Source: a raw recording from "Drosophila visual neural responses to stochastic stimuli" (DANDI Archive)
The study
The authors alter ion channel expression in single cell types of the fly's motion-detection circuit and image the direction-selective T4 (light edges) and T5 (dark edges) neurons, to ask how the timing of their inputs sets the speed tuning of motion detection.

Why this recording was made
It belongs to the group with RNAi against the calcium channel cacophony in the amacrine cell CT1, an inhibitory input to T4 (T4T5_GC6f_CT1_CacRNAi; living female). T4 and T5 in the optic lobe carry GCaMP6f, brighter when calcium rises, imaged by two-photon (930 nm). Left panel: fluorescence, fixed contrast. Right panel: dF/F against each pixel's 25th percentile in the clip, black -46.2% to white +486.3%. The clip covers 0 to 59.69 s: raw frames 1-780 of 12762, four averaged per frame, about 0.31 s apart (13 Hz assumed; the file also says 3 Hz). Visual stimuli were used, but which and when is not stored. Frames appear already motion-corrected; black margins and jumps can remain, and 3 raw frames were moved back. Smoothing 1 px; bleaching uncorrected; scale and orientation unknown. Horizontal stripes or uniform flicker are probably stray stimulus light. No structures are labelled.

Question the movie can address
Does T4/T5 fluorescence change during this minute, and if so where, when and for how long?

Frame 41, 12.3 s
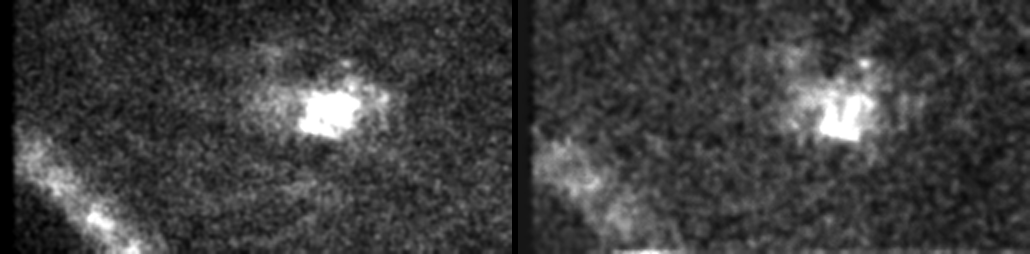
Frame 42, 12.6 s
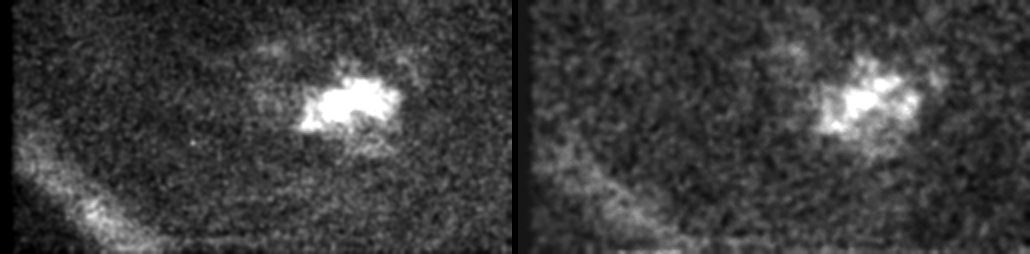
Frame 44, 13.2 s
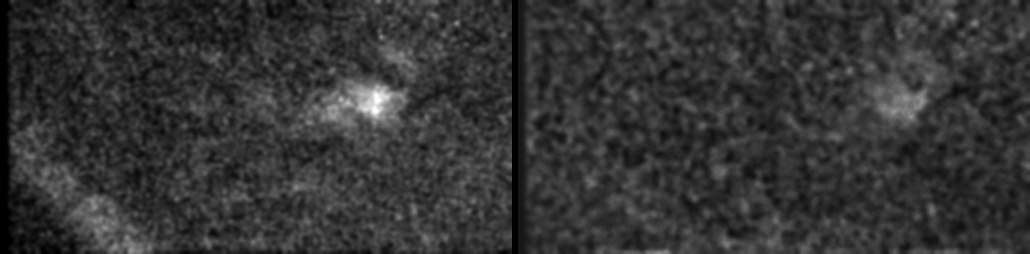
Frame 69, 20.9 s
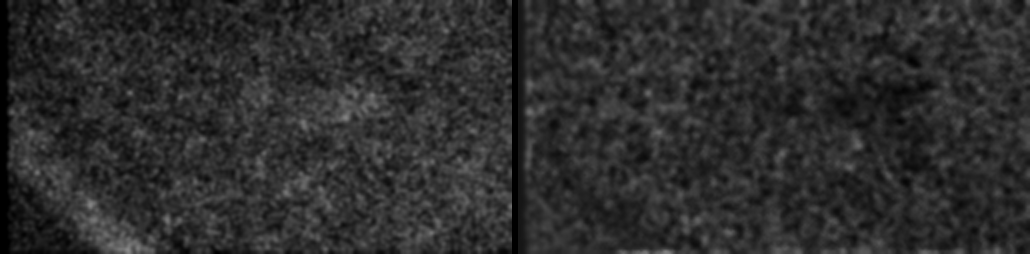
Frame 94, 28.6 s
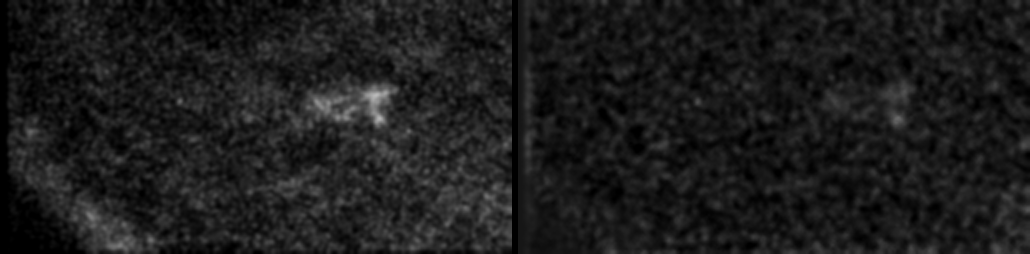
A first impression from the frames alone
Each row may respond faintly when the other is swept, a possible residual null-direction response. Seen: at 12.3 to 12.6 s haze and a small spot lie off the active cluster, close to where the other row responds at 34.5 s. At 34.8 to 35.1 s weak haze lies under the saturated patches, close to the cluster-row groups active at 11.4 to 11.7 s. Inference: each layer may respond weakly to its non-preferred direction. CT1 is proposed to supply inhibition that sharpens T4/T5 selectivity, so incomplete null suppression would bear on the knockdown. Out-of-focus light, fibres crossing between layers or cells preferring an orthogonal direction could look the same. No control is shown.

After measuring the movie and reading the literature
Faint opposite-row glow is real, cause unproven
In one fly, when one row of motion-detecting nerve endings lights up, parts of the neighbouring row that prefers the opposite direction glow faintly too; one unmanipulated fly shows at least as much, so the glow cannot be credited to the knockdown.

What cannot be decided comes first. The clip holds one light sweep per direction, no stimulus record, no repeats and no CT1 driver control; the timing test meant to separate a null response from a neighbour's signal did not discriminate.

Two adjacent rows of T4/T5 processes fire in sweeps of opposite order, row 1 in frames 36-45 and row 2 in frames 110-117 (r = -0.89 over 39 blocks that answer both). I infer two lobula plate layers and light edges moving in opposite directions.

The haze is real but patchy: 8 of 44 row-1 blocks and 7 of 36 row-2 blocks exceed 5 SD in the off direction. The clearest case is one spot in row 2, about 200 units over a quiet SD of 20 in frames 41-42, roughly 30% of its own preferred peak, with a dark gap toward the active row in frame 42. In the other sweep, parts of row 1 rise by 100-160 units, below the bright patches but hardly above them. Row medians are 0.088 and 0.074 of preferred in unsaturated pixels with the repaired frame removed, against at most 0.019 in quiet windows. Motion, saturation and the display baseline therefore do not explain it; four-frame averaging blurs its timing only.

Its cause is mixed or unresolved. For ordinary mixing: the ratio shrinks away from the other row, and a faint column links row 2 through row 1 to the axon-like strand. Against mixing by blur alone: the isolated spot, and row-1 haze that outlasts the row-2 signal above it with no bridge. For a true null response: slightly better timing agreement over 15 blocks. Against it: the isolated spot is about half a second later than predicted, and most blocks show nothing.

The CT1 link is unsupported. One Mi4 driver control gives 0.134 and 0.120, more than this fly; of the two other knockdown flies, one gives 0.036 and 0.135 and the other stays within its quiet range. Against my use of that control: it moved during the first sweep, and the second control was too noisy. A modest knockdown effect is thus not excluded.

The source paper could not be read. The nearest work I opened shows that blocking C2 or C3 raises off-direction T4 responses and discusses CT1 as a source of null suppression; null suppression in all T4/T5 subtypes and broad tuning in layers A and B are also published. Nothing new is established here.

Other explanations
1. Genuine small null-direction T4 response of normal size: about 33%. For: isolated spot; confined row-1 haze; similar or larger ratio in control other4. Undecided: mean timing error 0.47-0.65 frame from own-position prediction versus 0.77-0.81 from nearest opposite patch, over 15 blocks; a slight lean toward this rival, too small to count. Against: the spot block (134,24) peaks at 41.7, 1.6-1.9 frames (0.5-0.6 s) after both predictions; only 15 of 80 blocks show a signal.
2. Vertically or diagonally tuned, or out-of-plane, terminals as sole cause: about 6%. Untestable here. Broad tuning in layers A/B is published (PMC8769539).
3. Null suppression weakened by CT1 knockdown: about 4%. Against: control other4 ratios are larger than main, and knockdown other3 is within its quiet range. Not excluded: one usable control fly, with motion, and not a CT1 driver control. Knockdown other2 gives 0.135 in one direction.
4. Scatter alone: under 2%. Fails on the gap and the asymmetric tail; likely contributes within about 8 px of the border.
5. Stray light, motion or processing artefact: under 1%. Stray light is slow and was subtracted; motion, saturation and the repaired frame were checked.

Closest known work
Nearest opened: PMC13211874 (passages opened). T4/T5 responses imaged in the lobula plate with a per-pixel DSI = (PD-ND)/PD; blocking C3 significantly raises T4 null-direction responses and blocking C2 raises responses more than 90 degrees from preferred; CT1 is discussed as a possible source of null suppression. Same: null responses depend on inhibition. Differs: C2/C3, not CT1; full direction sets and replicates. Left as new here: nothing established; at most one unreplicated delayed spot in a CT1-knockdown fly.
PMC5582866 (passages opened): all T4/T5 subtypes use null-direction suppression; layers 1 and 2 prefer front-to-back and back-to-front. Same row logic; no CT1 knockdown.
PMC8769539 (passages opened): broad diagonal tuning in layers A and B; no inhibition manipulated.
PMC8371135 (abstract only): CT1, Tm2 and Tm9 carry ON information to T5; contrast opponency rather than null direction.

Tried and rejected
Scatter alone: rejected (a check gap and asymmetry). Saturation, frame 115 and motion as the cause: rejected for this movie. Knockdown-specific effect: not supported, though the control set is weak. Paired-sweep timing: did not discriminate, because the rows share a visual map. Dark-edge sweeps as a repeat: preferred peaks of about 100-200 in frames 76-82 and 153-155 are too weak to reveal a 10% off-direction signal. Control other6: too noisy. The first background estimate was wrong for frame 115 and replaced.

